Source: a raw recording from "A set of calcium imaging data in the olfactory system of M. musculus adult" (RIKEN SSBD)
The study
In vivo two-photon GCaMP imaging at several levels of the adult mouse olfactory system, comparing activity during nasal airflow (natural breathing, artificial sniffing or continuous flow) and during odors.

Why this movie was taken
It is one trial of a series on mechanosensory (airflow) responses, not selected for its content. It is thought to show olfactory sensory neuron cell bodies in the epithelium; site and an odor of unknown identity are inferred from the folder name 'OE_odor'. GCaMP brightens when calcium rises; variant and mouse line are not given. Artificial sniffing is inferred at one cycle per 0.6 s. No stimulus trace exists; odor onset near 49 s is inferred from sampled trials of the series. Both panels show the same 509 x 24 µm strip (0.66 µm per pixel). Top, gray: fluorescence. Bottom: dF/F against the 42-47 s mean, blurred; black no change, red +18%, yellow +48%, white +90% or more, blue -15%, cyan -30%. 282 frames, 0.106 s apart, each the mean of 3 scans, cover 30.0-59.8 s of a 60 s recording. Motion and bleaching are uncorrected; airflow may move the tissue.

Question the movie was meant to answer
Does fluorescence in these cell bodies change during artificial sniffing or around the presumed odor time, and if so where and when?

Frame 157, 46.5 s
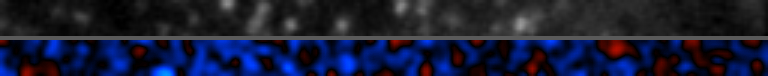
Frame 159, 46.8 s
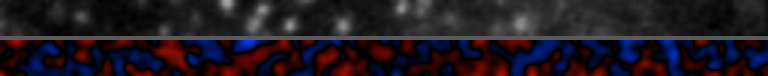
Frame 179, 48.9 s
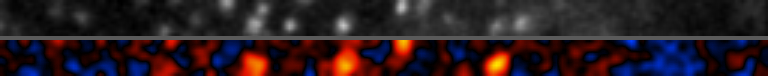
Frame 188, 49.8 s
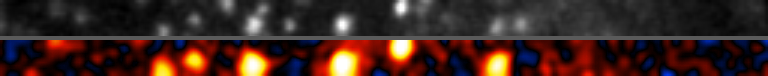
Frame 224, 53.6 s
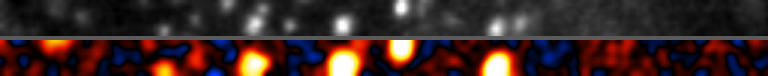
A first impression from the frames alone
Responders are recruited in order along the epithelium, away from the haze. Seen: the dim soma beside the haze rises first (about 48.3 s). The edge soma, the isolated mid-strip soma and the responding cell of the pair follow by 48.5-48.9 s. The two weak cells farther from the haze are visible only from about 49.0 s, and the cell near the opposite end is the slowest. Onset order therefore largely follows position over roughly 290 µm. Established: nasal airflow would cross this distance far faster than 0.7 s, and small-molecule diffusion in mucus far slower. Inference: a simple odor front fits poorly. Receptor sensitivity that happens to follow position, or uneven mucus depth or local airflow, are alternatives. Seven cells can line up by chance, and dim cells may appear to start late.

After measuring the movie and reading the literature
Smell cells repeat their timing; no direction shown
Seven smell-sensing nerve cells in one patch of a mouse's nose start responding at times spread over about 0.6 seconds, in a similar order in four of four recordings, but the order was not shown to follow their position along the tissue.

Against the claim first: onset time does not follow position significantly by any method tried. With all seven cells the rank correlation is between -0.61 and +0.11 (permutation p 0.17-0.84). Leaving out the dim border cell gives -0.71 to -0.77 (p 0.09-0.14) for early-onset methods, a lean in the claimed direction from a subset chosen afterwards. The deciding tests (another odor in this field, reversed airflow, wider fields) cannot be run here.

What is seen is asynchrony. Mouse olfactory sensory neurons usually express one receptor each (established), so neighbours can differ greatly. In this strip the dim cell beside the haze begins at about 48.14 s and the two weak cells at about 48.66-48.72 s. At 48.4-48.7 s the first is up by 0.35 while the weak pair are at zero. The order of the seven cells is concordant over four of four trials by hinge fits (Kendall W 0.87-0.97), and a simulated common onset with linear rises gives at most 0.16 s of spread against 0.58 s seen. Motion correction and nonresponding cells do not explain it.

The limits are as important. The haze-side cell leads the five cells between it and the border cell in four of four trials by hinges, but in three at 10% of own peak, two at 20% and none at 50%, and with the border cell counted it is strictly first in at most three of four. At 10% of peak the order itself is weak (W 0.44, p 0.09). The border cell, which the first reader called slowest, starts before both weak cells in four of four trials by hinges but in only two, one and none by the three thresholds; it is dim and its start is unsettled. The middle three show no firm order: 253 before 401 px in four of four by hinges, none of four at half-rise.

Processing could exaggerate lateness of dim cells by eye and clip bright peaks, but three-scan averaging cannot create a half-second spread.

The cause is untested. I favour cell-specific sensitivity or kinetics acting on a stimulus that builds up over a sniff or two (about 60%), since rise shapes differ as well as start times. Onset does not track peak size significantly (p 0.44 for seven cells, 0.058 for six). A local gradient remains possible.

The nearest paper I opened, PMC9354957, already reports that latency varies among these somata. What is added is only repeatability of the order in seven cells of one field. The source paper could not be read; the record does not mention order.

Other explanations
(a) Position-dependent arrival (odor front, sorption, mucus or flow gradient), about 12%. For: six-cell rho -0.71 to -0.77; the slope is about -200 ms per 100 µm. Against: p 0.09-0.14 even after dropping the cell that fits least, p 0.17-0.84 with all seven; kinetics differ by cell. One fixed field cannot exclude it.
(b) Detection or shape effect: weak cells look late and convex rises push fitted onsets later, about 10%. For: convex fits move onsets 0.2-0.6 s earlier, and threshold methods weaken the order (W 0.44, p 0.09 at 10% of peak). Against: at 48.4-48.7 s, averaged over four trials, the weak cells are at 0.022±0.018 and -0.016±0.026 while the first is at 0.349±0.012; common-onset simulation fails to give the spread; quadratic fits keep W at 0.88.
(c) Sniff-by-sniff recruitment, about 7%: spread is near one 0.6 s cycle, but the derivative test was spoiled by motion at that period.
(d) Tissue movement, about 3%: nonresponders stay near zero and motion correction changes averaged hinge onsets by at most 0.02 s.
The rest, about 8%, is unassigned.

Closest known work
Nearest: PMC9354957 (opened, passages): in vivo imaging of 410 OSN somata in one field; waveform and response latency varied from cell to cell, read as multiple OSN subtypes. Same: heterogeneous soma latency. Left as new here: only that the latency order of seven cells is concordant over four repeats; no spatial rule.
PMC7335155 (opened, passages): OSN somata in the epithelium; responses remarkably stable across trials of the same odor when respiration is stabilised; diverse subtypes in a small patch. No spatial onset order in the passages read.
PMC6397951 (opened, passages): juxtaglomerular onset latencies are glomerulus-specific within about 150 ms, attributed to heterogeneous OSN input. Differs: bulb, postsynaptic, faster.
PMC6826284 (opened, passages): mouse sorption against EOG maps, no relation. Differs: whole-turbinate scale, not onset order of single cells.
PMC6597857 (abstract opening only): inhalation-linked dynamics of bulb cell types including OSNs.

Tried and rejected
Translation-based motion correction and nonresponder regression (order kept); linear, 1.5-power and quadratic hinges; several fit ends; 10, 20 and 50% of own-peak crossings (weaken or reorder; at 50% the first cell is last); alternate ROIs and background strips; common-onset simulation (rejected for linear rises); onset against peak size (not significant); sniff-by-sniff steps in the derivative (inconclusive). Withdrawn from my first draft: that the middle three simply run opposite to the claim, and that the border cell's early start is secure; both depend on method.
Could processing have made it? Frames are means of 3 scans (0.106 s), so gaps such as 253 against 342 px (0.04 s) are not resolved, but averaging applies equally to all cells and cannot make the 0.5-0.6 s spread. Fixed contrast, gamma and 8-bit clipping affect bright cells near peak, so 20% and 50% of-peak times are biased for them. dF/F scaling and colour thresholds can make dim cells look late by eye. Light smoothing and the narrow strip may mix in out-of-strip signal for the border cell. The excerpt starts at 30 s, well before onset. Baseline noise is nearly uncorrelated between trials (0.01-0.12), so they are not copies.

